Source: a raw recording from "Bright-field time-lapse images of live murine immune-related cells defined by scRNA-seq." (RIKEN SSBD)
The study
The depositors filmed single live mouse cells in bright field, isolated each with an automated cell picker, and assigned its type by single-cell RNA sequencing. One set covers three cell lines (T cell, leukemia, hematopoietic progenitor); the other covers primary peripheral blood mononuclear cells (CD4+ T, CD8+ T and B cells).

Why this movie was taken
It is one recording of many in the primary blood set, collected to pair live images with a sequencing-defined cell type; it was not chosen for an event and may be uneventful. It shows one primary CD4+ T cell. Imaging: Nikon Ti2-E inverted microscope, 20x objective, one focal plane, no fluorescent marker; grey level is optical contrast and depends on focus. There are 30 frames, 1 min apart, 0 to 29 min. The field is a 32 x 32 µm crop, 0.08 µm per pixel after 4x bicubic enlargement from 0.32 µm, so fine detail is limited. Contrast is fixed; no frames were dropped or averaged. The crop appears re-centred on the cell (inferred), so travel cannot be read. No treatment or control is recorded; medium, temperature and substrate are unknown.

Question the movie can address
What, if anything, changes in the cell's outline, size, internal texture and optical contrast over 29 min?

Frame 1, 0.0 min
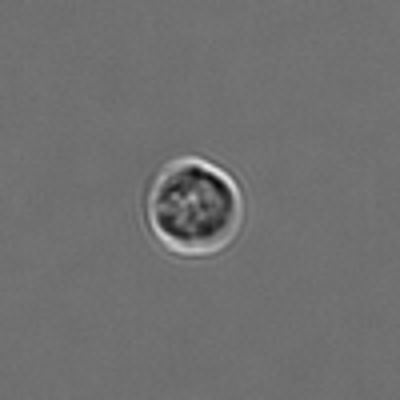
This CD4+ T cell is a circulating helper lymphocyte. In such cells a large nucleus packed with condensed chromatin fills most of the volume, leaving a thin shell of cytoplasm with a few mitochondria. Beneath the membrane, an actin-myosin cortex under tension pulls a resting cell towards a sphere. Known T cells break that symmetry when chemokine, adhesion or antigen-receptor signals drive actin polymerisation at one side and contraction at the other, giving a leading edge and a rear uropod. Dying cells instead bleb, shrink or swell and lose contrast. With no stimulus recorded, the movie asks which of these, if any, this cell does unprompted over half an hour.

At the start the cell is rounded but lopsided, about 7.6 µm across its refractile rim, which fits a small, unactivated lymphocyte. The dark, textured body, nearly 6 µm wide, sits off-centre and leaves a smooth pale crescent along one side, either organelle-poor cytoplasm or a shallow bulge of the cortex. The flank opposite part of that crescent is slightly flattened and meets its neighbour at a blunt corner, perhaps a local difference in cortical tension or an early protrusion; a single frame cannot tell. The edge is smooth and closed, with no discrete bleb or lamellipodium, so the membrane appears intact. The mottled interior probably reflects clumped chromatin overlaid by organelles, although one unlabelled focal plane cannot separate nucleus from cytoplasm.

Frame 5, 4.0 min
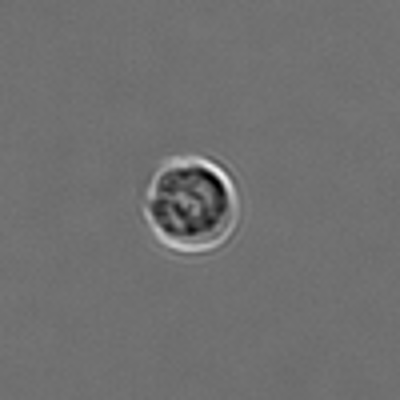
The T cell is restless but has not polarised: its outline and interior change from minute to minute without settling into a front and a rear. The blunt corner and the first pale crescent are both gone by 1 min, when the cell is nearly circular, so neither was the start of a lasting protrusion. The cell then turns angular, and by 3 min a pale crescent again separates the dark, textured body from the rim, on the same general side as at the start. At 4 min a similar crescent lies nearby, and the opposite rim has a small notch.

Such quick, reversible changes probably reflect local shifts in actin-myosin tension, with the crescent being organelle-poor cytoplasm, possibly in a shallow bulge or thin lamella. The mottling also rearranges beyond recognition each minute. A weakly attached cell rolling, or a focus shift, could explain that, but free rolling should bring the crescent out on other sides as well, so small rocking is the more likely movement. Overall size and the refractile rim persist, so nothing suggests swelling, shrinkage or membrane failure.

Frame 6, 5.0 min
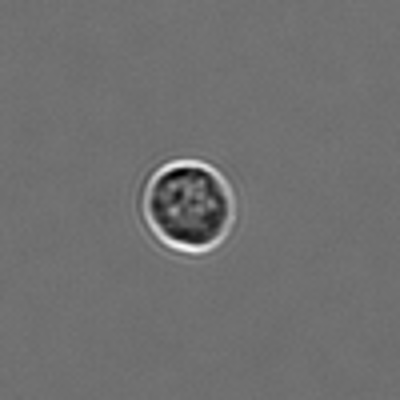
The T cell smooths its edge again within a minute but does not become circular. The pale crescent and the notch seen at 4 min are both gone, the dark body reaches the rim all the way round, and the rim is a closed ring. The cell is nevertheless oval, about 7% longer than wide, with a blunt bulge at one end, so it is no rounder overall than a minute ago. If the crescent was a shallow bulge of cytoplasm, its cortex has probably regrown actin and myosin and pulled it back in; in other cells, blebs are retracted this way over about one to two minutes [PMC4632591]. Equally, the cell may have rocked so that the bulge now lies above or below the focal plane, and the wholly new mottling fits that at least as well.

Either way, the asymmetry did not mature into a leading edge. The cell's diameter is about the same and its edge is still strongly refractile, so the notch was not a lasting break in the membrane.

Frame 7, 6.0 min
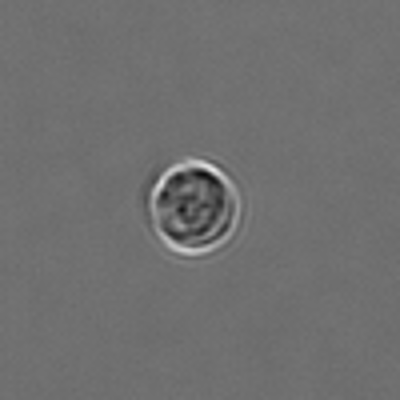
The T cell again shows an off-centre layer beneath its surface, while its outline stays nearly round. A curved line now separates the textured body from a narrow crescent along one side, and the outer rim continues around both. The inner contour may be the edge of an off-centre nucleus, with the cytoplasm gathered into a cap beside it. It could also be cortex left behind where the membrane has lifted into a shallow bleb, but the outline barely bulges there, which favours the first reading.

The crescent's return after one minute makes a single bulge that was pulled back for good less likely. It reappears in the same quarter of the cell as at 4 min, which fits repeated local relaxation and contraction of one patch of cortex, or a lopsided cell rocking to and fro; continued rolling would more likely carry it elsewhere. The mottling has changed again, and the thinner, fainter rim may reflect a small focus change. Overall size is similar and the rim stays closed apart from a small step, so neither polarisation nor lysis is evident.

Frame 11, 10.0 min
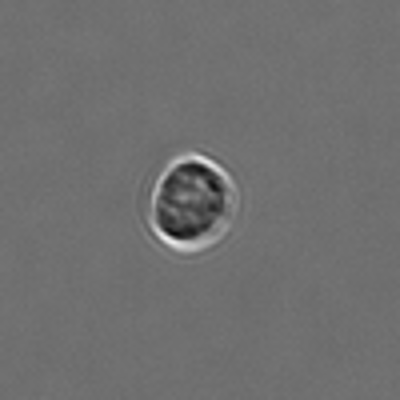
The T cell now holds a lopsided internal layout for several minutes, while its outline still fluctuates. From 6 to 10 min a pale crescent stays on roughly the same side of the dark body, broad at 7 and 8 min, narrower at 9, and plain again at 10. This favours an off-centre nucleus with organelle-poor cytoplasm gathered beside it, or a thin, shallow bulge of the cortex, and it weakens my earlier idea of a freely tumbling cell, which should carry the crescent to other sides. Small rocking or focus shifts could still account for the mottling, which is new in every frame.

By 10 min the nearly round cell has become angular, with flatter flanks meeting at a blunt corner away from the middle of the crescent, probably through uneven cortical tension. Corner and crescent do not line up as one front-to-rear axis, so this is not established polarity. The rim stays closed and size is similar, with no sign of lysis.

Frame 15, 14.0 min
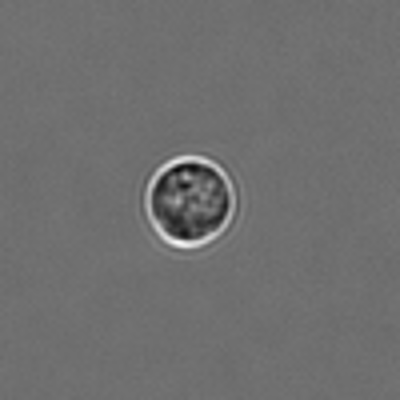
The T cell relaxes from its angular, lopsided state back to a near-sphere, in steps over about four minutes. By 11 min its flanks have rounded, but a curved inner line still sets off a narrow crescent on the same side as before. By 12 min that crescent has shrunk to a faint pale patch behind a blunt bulge, and by 14 min the textured body reaches an even, closed rim. The cortex has probably evened out its tension and drawn in a shallow bulge, although an off-centre nucleus rocking back under its cytoplasm would look similar.

The interior has also calmed: a dark spot beside a pale patch can be followed from 12 to 14 min, drifting a little around the cell along with a darker area near the rim. This suggests slow rotation of the cell or its contents, and that the mottling no longer changes wholly each minute. With size similar and the rim refractile, the asymmetry again ended without polarity or damage.

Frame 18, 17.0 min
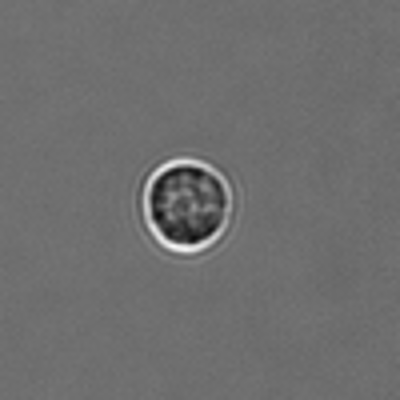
The T cell briefly reopens a gap beneath its surface and then closes it, so the calm at 14 min was a pause rather than the end of its fluctuations. By 15 min a narrow crescent has opened along one flank, on the side where the earlier crescents lay, with the body's edge showing inside a thin, faint outer rim. By 16 min only an oblique pale line remains inside that flank under a closed rim, and at 17 min the body meets the rim again, although the cell is now slightly oval, about 6% longer than wide. Appearing within a minute and fading over about two fits a shallow bleb, in which membrane lifts off the cortex and regrowing actin and myosin then pull it back; a shifted nucleus or focus change remains possible.

The dark spot followed to 14 min is lost by 15. A pale arch, then a ring around a darker centre, stays near mid-cell from 15 to 17 min, which argues against a large roll as the flank closes, unless the ring is partly the sphere's own lensing. With size little changed and no front or rear, the cell still looks intact and unpolarised.

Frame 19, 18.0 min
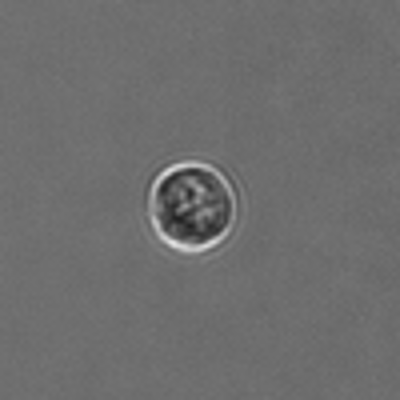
The T cell stays close to spherical this minute, so its cortex is holding a fairly even tension overall, with one small local disturbance. On one flank, a pale patch now lies just inside the rim, which is dimmer there and has a slight step. This could be the start of another shallow bulge or a thin pocket of organelle-poor cytoplasm. With one frame and no real protrusion, it is no more than a candidate.

Inside, the central ring seen to 17 min has given way to a darker spot under a pale arch, set off-centre. If these are the same structure, the cell or its nucleus has tilted slightly, and the ring was not merely the sphere's lensing; their identity is uncertain because the surrounding mottling has also changed. The whole rim is thinner and the dark margin beneath it paler, while the mottling at mid-cell is as strong as before. A small focus shift would explain that combination without any loss of cell contents. Diameter is little changed, so shrinkage or swelling is not evident, and no front or rear has formed.

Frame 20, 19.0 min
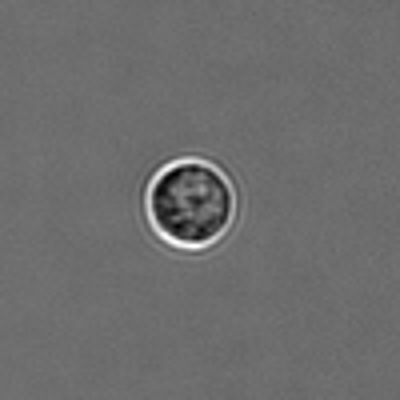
The T cell has rounded into one of its most regular shapes so far, so the local disturbance seen at 18 min did not grow into a bulge or protrusion. The pale patch and the step beside it are gone, the dark body meets the rim all round, and the rim is a closed ring. An evenly tensed cortex would produce this, perhaps after drawing in a tiny bulge. A slight tilt or refocus could also hide a thin pocket of cytoplasm, and the thicker, brighter rim does point to a focus change.

The dark body keeps its width, so the broader rim is not swelling, and the return of a dark margin beneath the rim supports reading its paler state at 18 min as optical, not as lost contents. Inside, a dark spot now sits near mid-cell with a fainter one off-centre; either could be the spot from 18 min, so rotation cannot be judged. The cell remains intact and unpolarised.

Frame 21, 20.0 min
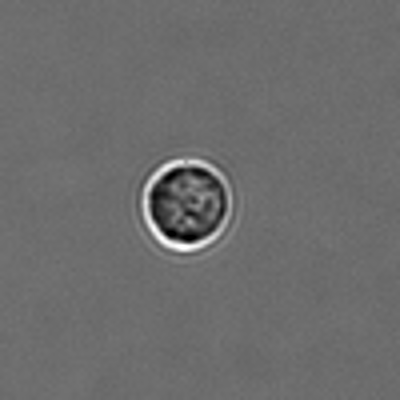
The T cell keeps its near-spherical shape but loses a little of the regularity it had at 19 min, so its cortex is still making small local adjustments. One flank has flattened slightly into a blunt corner, probably through a modest difference in cortical tension. Almost opposite, the rim carries a tiny dim gap. At about 0.3 µm it is only one camera pixel wide, near the limit of what this recording can resolve, so it may be a speck or a detector flaw and is weak evidence for any change in the membrane. The body behind it keeps its edge and the diameter is unchanged, so a rupture is unlikely.

Inside, small dark spots still lie near mid-cell, but the rest of the mottling has rearranged and dark material now gathers under the rim beside the corner. Organelles or chromatin may have shifted, or the cell may have tilted slightly; one plane cannot decide. Corner and gap are too slight, and too new, to be called a front and rear.

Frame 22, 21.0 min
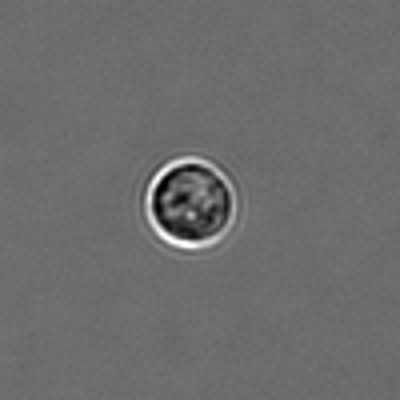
The T cell evens out most of the irregularity it had at 20 min, so the blunt corner was not an early front or rear. The rim is continuous where the tiny gap was, so that mark was a speck or a recording flaw rather than a rupture. The corner has softened, while a different flank is now slightly flatter and its rim thinner. Cortical tension has probably shifted around the surface without building up at one site, although a small tilt of an imperfect sphere would look much the same.

Inside, a compact pale spot lies close to where a pale patch sat a minute ago, but a broad dark patch has appeared beside it and the small mid-cell dark spots are no longer recognisable. Organelles or chromatin may have moved, or a slightly different level of the cell is in focus. Diameter and edge contrast hold, so the cell still looks intact and unpolarised.

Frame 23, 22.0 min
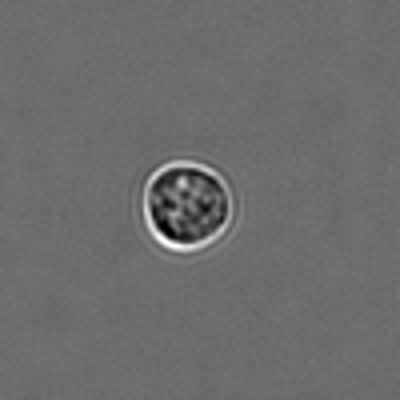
The T cell drifts slightly out of round again, continuing its small surface adjustments without building a front. One flank has straightened and meets its neighbour at a soft corner, and the opposite side is also a little flatter. Unevenly shared cortical tension would produce this, though tilting of an imperfect sphere would too.

Inside, the pale spot of 21 min is gone from near mid-cell, and a similar one now sits close beneath the rim on the far side. If it is the same structure, it crossed nearly 3 µm in a minute, which would most simply mean the cell rolled. Dark patches remain in roughly similar places on either side of mid-cell, however, which argues against a large roll if they are the same material. More likely, these are two different granules or chromatin gaps coming into focus, since the surrounding mottling is also finer and new.

Diameter holds and the rim stays closed, so there is no sign of swelling, blebbing or lysis.

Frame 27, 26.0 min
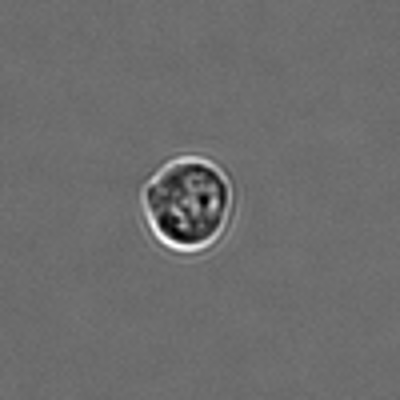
The T cell rounds up and then deforms again, ending with one of the sharpest corners so far. At 23 min a narrow pale crescent lies inside one flank under a thin, dim rim; by 24 min it is gone and the cell is nearly circular, repeating the earlier cycle of a shallow bulge, or off-centre body, that lasts a minute or so. At 25 min that flank is flattened and slightly stepped, and the flank across the cell has straightened too. By 26 min the latter ends in a blunt point with a small step in the rim.

Textured material reaches almost into this point, unlike the pale crescents, so a clear, organelle-free bleb is less likely. Local cortical contraction, a small actin-driven protrusion or a tilted, lopsided cell could each produce it; one frame cannot show whether it will persist. The interior mottling is new each minute. With size similar and the rim closed, the cell looks intact, and no matching rear has formed.

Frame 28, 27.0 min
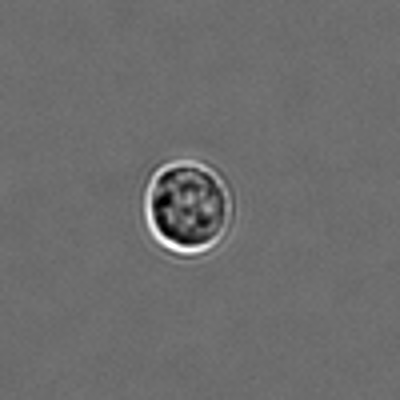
The T cell pulls in its blunt point within a minute and returns to a smooth, slightly oval shape, so the sharp corner at 26 min was not the start of a lasting leading edge. The step in the rim beside it is gone too, and the cell is a little narrower across that side, as expected if a small projection was lost without any general shrinkage. Cortical actin and myosin probably evened out their tension, or a small protrusion was withdrawn. Tilting of a lopsided cell could also have hidden the point.

Inside, a dark spot now sits about 1.5 µm from where a similar one lay, and a dark patch near the opposite rim has shifted in the same rotational sense. That would fit a partial turn of the cell or nucleus, but a neighbouring pale patch has barely moved and other mottling is new, so the match is tentative. The opposite flank's rim is thinner and dimmer yet closed, so the cell still looks intact and unpolarised.

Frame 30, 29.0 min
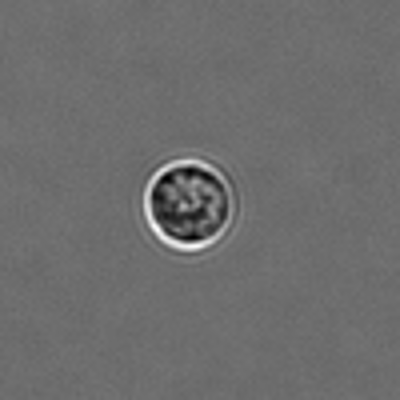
The T cell pushes out one more low, broad bulge and takes it back within about two minutes, ending the movie close to a sphere. By 28 min the flank whose rim was already thin at 27 min bulges outward between two small steps in the rim. By 29 min that flank is smooth and the rim is a closed ring, still thinner on that side. A local weakening of the cortex, let out by internal pressure and then pulled in by regrown actin and myosin, fits this timing. However, mottled material fills the bulge, so it is not a clear, organelle-free bleb, and a brief actin-driven protrusion or a lopsided cell tilting remains possible. It arose roughly opposite the point seen at 26 min, but on the side where the pale crescents have opened all along, so that side may be a softer or organelle-poor region of the cell, although no front forms there. The interior pattern is again new and cannot be tracked.

Over 29 min the cell's outline fluctuated reversibly, with no lasting polarity, spreading or sign of death. Its outer diameter eased down only slightly, from about 7.4 to 7.2 µm, as the crescents became rarer, and the dark body did not shrink. Its edge and mottling grew more contrasted in the second half, most simply through a change in focus or in the cell's height. That fits a live, resting lymphocyte, although bright field alone cannot prove viability.

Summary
A resting CD4+ T cell stays nearly spherical because a contractile actin-myosin cortex tensions its membrane around a large nucleus. Known T cells polarise when signals concentrate protrusion at one side and contraction at the other. This cell repeatedly lost its roundness and regained it, without keeping a front or rear. It began with a blunt corner and a pale crescent beneath the rim, both gone by 1 min. A crescent appeared again at 3–4 min, vanished at 5, returned at 6, stayed on roughly one side to 11 and faded by 14. Briefer crescents opened at 15 and 23 min. All lay in the same half of the cell. A sharp corner at 26 min, on the other side, and a broad bulge at 28 min, on the crescent side, were each lost within a minute, and the cell ended almost circular at 29 min. Local relaxation and recovery of cortical tension probably drove these changes, although a lopsided cell rocking, an off-centre nucleus or focus shifts could have contributed. The rim stayed essentially closed.

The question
The movie answers this partly. The outline clearly changes and recovers: it is angular and 11% longer than wide at 10 min, and within about 2% of circular at 1, 19 and 24. Size falls only slightly: the outer diameter averages 7.4 µm in the first ten minutes and 7.2 µm in the last ten, while the dark body stays about 6 µm, so this is not clear shrinkage. Internal texture changes beyond recognition in most frames, but one focal plane cannot separate organelle movement from cell tilt. Contrast dips briefly, as at 18 min when the body's margin pales, but it also rises lastingly: from about 14 min the rim is roughly 30% stronger, and the mottling is stronger by the last ten minutes. Focus or the cell's height could explain this. No spreading, lasting polarity or lysis appears; another CD4+ T cell in the dataset shows what polarity would look like, elongating with a rear projection. Causes and viability remain unresolved.

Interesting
1. The cell's crescents mostly last one to two minutes, but one persisted from 6 to 11 min, and they recur on one side. Brief ones may be shallow blebs at a weak patch of cortex and the long one off-centre cytoplasm. Confidence is moderate for the timing, low for the cause; a CD8+ T cell in the dataset also has its weakest rim on that side, so uneven illumination may favour seeing them there. Image membrane and F-actin reporters every few seconds, with and without myosin inhibition.

2. The dark body is flattened during the long crescent, about 6.2 by 5.2–5.3 µm at 10 min against 6.1–6.2 by 5.8–5.9 at 29, so it narrows across one axis only. The nucleus may deform or turn with the cell. Confidence is low to moderate, because focus affects the apparent edge. Test with a DNA dye and z-stacks.

3. The interior pattern usually becomes unrecognisable within a minute, yet it could be followed from 12 to 14 min, turning by about 30 degrees, and again between successive frames from 15 to 17. The cell may alternate between stirring or rocking and near-rest. Confidence is low to moderate. Faster stacks with nuclear and mitochondrial dyes, compared with fixed cells, would separate active motion from passive tilt and focus drift.

